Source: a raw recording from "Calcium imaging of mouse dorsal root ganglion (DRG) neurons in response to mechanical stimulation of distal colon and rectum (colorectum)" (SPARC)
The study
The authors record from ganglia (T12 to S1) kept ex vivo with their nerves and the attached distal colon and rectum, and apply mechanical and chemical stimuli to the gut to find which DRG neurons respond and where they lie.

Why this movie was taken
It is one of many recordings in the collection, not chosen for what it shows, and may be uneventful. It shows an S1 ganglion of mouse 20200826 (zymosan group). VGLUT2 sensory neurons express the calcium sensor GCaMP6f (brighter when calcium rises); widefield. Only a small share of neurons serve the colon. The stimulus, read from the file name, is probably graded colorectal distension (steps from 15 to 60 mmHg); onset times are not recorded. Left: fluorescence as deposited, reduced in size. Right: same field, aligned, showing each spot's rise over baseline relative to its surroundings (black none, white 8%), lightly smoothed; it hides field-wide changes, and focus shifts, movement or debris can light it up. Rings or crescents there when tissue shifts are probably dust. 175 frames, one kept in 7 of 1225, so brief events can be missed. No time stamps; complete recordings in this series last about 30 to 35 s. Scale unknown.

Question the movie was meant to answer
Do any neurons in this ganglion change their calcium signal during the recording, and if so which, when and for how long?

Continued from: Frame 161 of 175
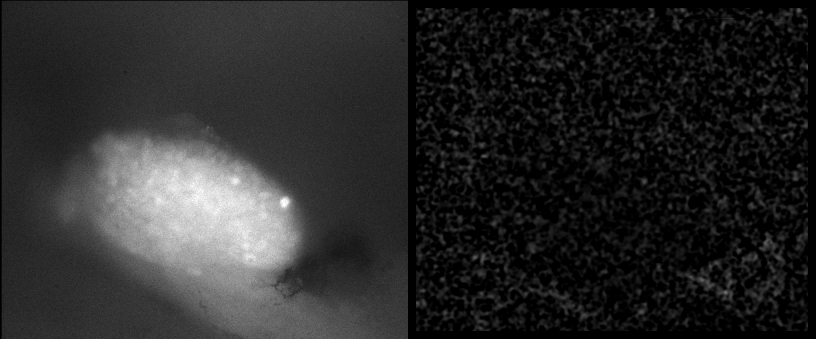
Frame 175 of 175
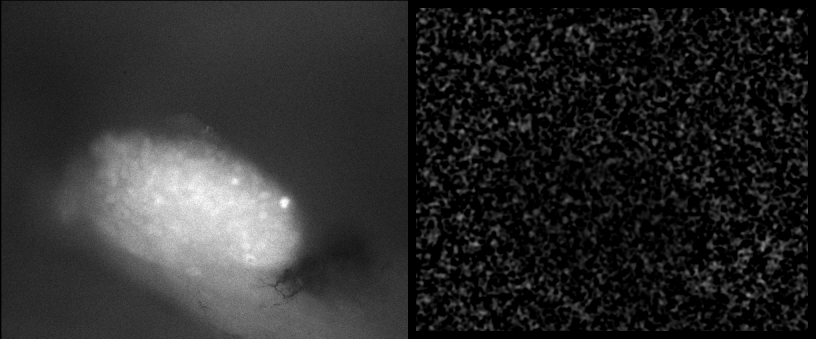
No neuron shows a convincing calcium response over these last 14 frames, probably about 2.5 s, and the ganglion stays nearly still. The small upper soma, already faintly visible, strengthens slightly and holds, while the diffuse signal persists around the pigmented cells. Weak firing could produce this, but its slow return alongside that tissue supports the positional explanation. In the final frame it is lost in grain that strengthens even outside the tissue, so its disappearance does not report calcium clearance.

Across the recording, therefore, most somatic signals follow tissue movement. The one exception is the weak, probable rise in the mid-ganglion soma around frames 90 to 106, which does not follow the displacement steps. No soma responds clearly to each step. Colonic afferents may be few here, since only 8% of those mapped in related work lay in S1 (PMC6513768), or they may be out of focus or not driven strongly enough for GCaMP6f to report their spikes. Repeated displacement and unrecorded pressure mean small or brief responses cannot be excluded, and a lack of distension-sensitive neurons in this ganglion cannot be inferred.

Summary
This S1 ganglion holds sensory somata wired to the distal colon and rectum. Stretch should make colonic afferents fire. Spikes that invade a soma open calcium channels, and GCaMP6f should brighten.

Most somatic signals here follow movement. The ganglion was displaced four times, at frames 7, 40, 73 and 106 (about 1, 8, 14 and 20 s if the recording has the usual length), and released at about frames 32, 65, 97 and 130 (about 6, 12, 18 and 25 s). Each shift was larger than the last, about 3, 4, 5.5 and 8.5% of the ganglion's length. From about frame 139 it lay nearly still.

The small upper soma dimmed and spread in the three larger displacements and sharpened in every release. The brightest body sharpened when displaced. Both therefore report focus. One mid-ganglion soma is the exception: it probably gave a weak calcium rise.

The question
The movie answers this only partly. The mid-ganglion soma rises by about 2% from about frame 90, with humps near 98 and 104, and is mostly gone by 106 (probably about 3 s). It spans the third release rather than following any step, so it is no clear distension response.

No other soma gives a rise separable from movement. The upper soma (present at the start, returning after each release), the brightest body (strongest in the displaced periods) and the far-end arc (faint in the third hold, strong from 107 to 130) all follow position. The arc's cells did not gain fluorescence; their surroundings dimmed. The quiet stretch from 139 shows no strong lasting activity.

Small, brief or out-of-focus responses could be hidden, especially during displacement. A lack of colonic afferents cannot be inferred.

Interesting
1. The displacements start 33 frames apart, last about 25 frames and grow. Another recording of this ganglion and one from a different mouse shift at the same frame numbers, within one frame. Related work uses computer-controlled 5 s steps of 15, 30, 45 and 60 mmHg (PMC6513768), so the movement very probably marks the four distension steps. Confidence is high for timing, moderate for pressure; a synchronised pressure record would settle it.

2. The mid-ganglion soma's rise is close to the noise, but the soma at the same place in another recording of this ganglion gives a clear 3% signal that fades over about 1 s. It may be spontaneously active or driven by something other than held stretch. Confidence is moderate that the rise is real, low for its cause; longer baseline recordings with the ganglion clamped would test it.

3. Dark branched cells where the nerve meets the ganglion are probably melanocytes, which also occur in mouse meninges (PMC4658736). In the largest displacement they blur while the far end sharpens, so the pull probably tilts the ganglion. Confidence is moderate; melanocyte-marker staining and volume imaging would test these.

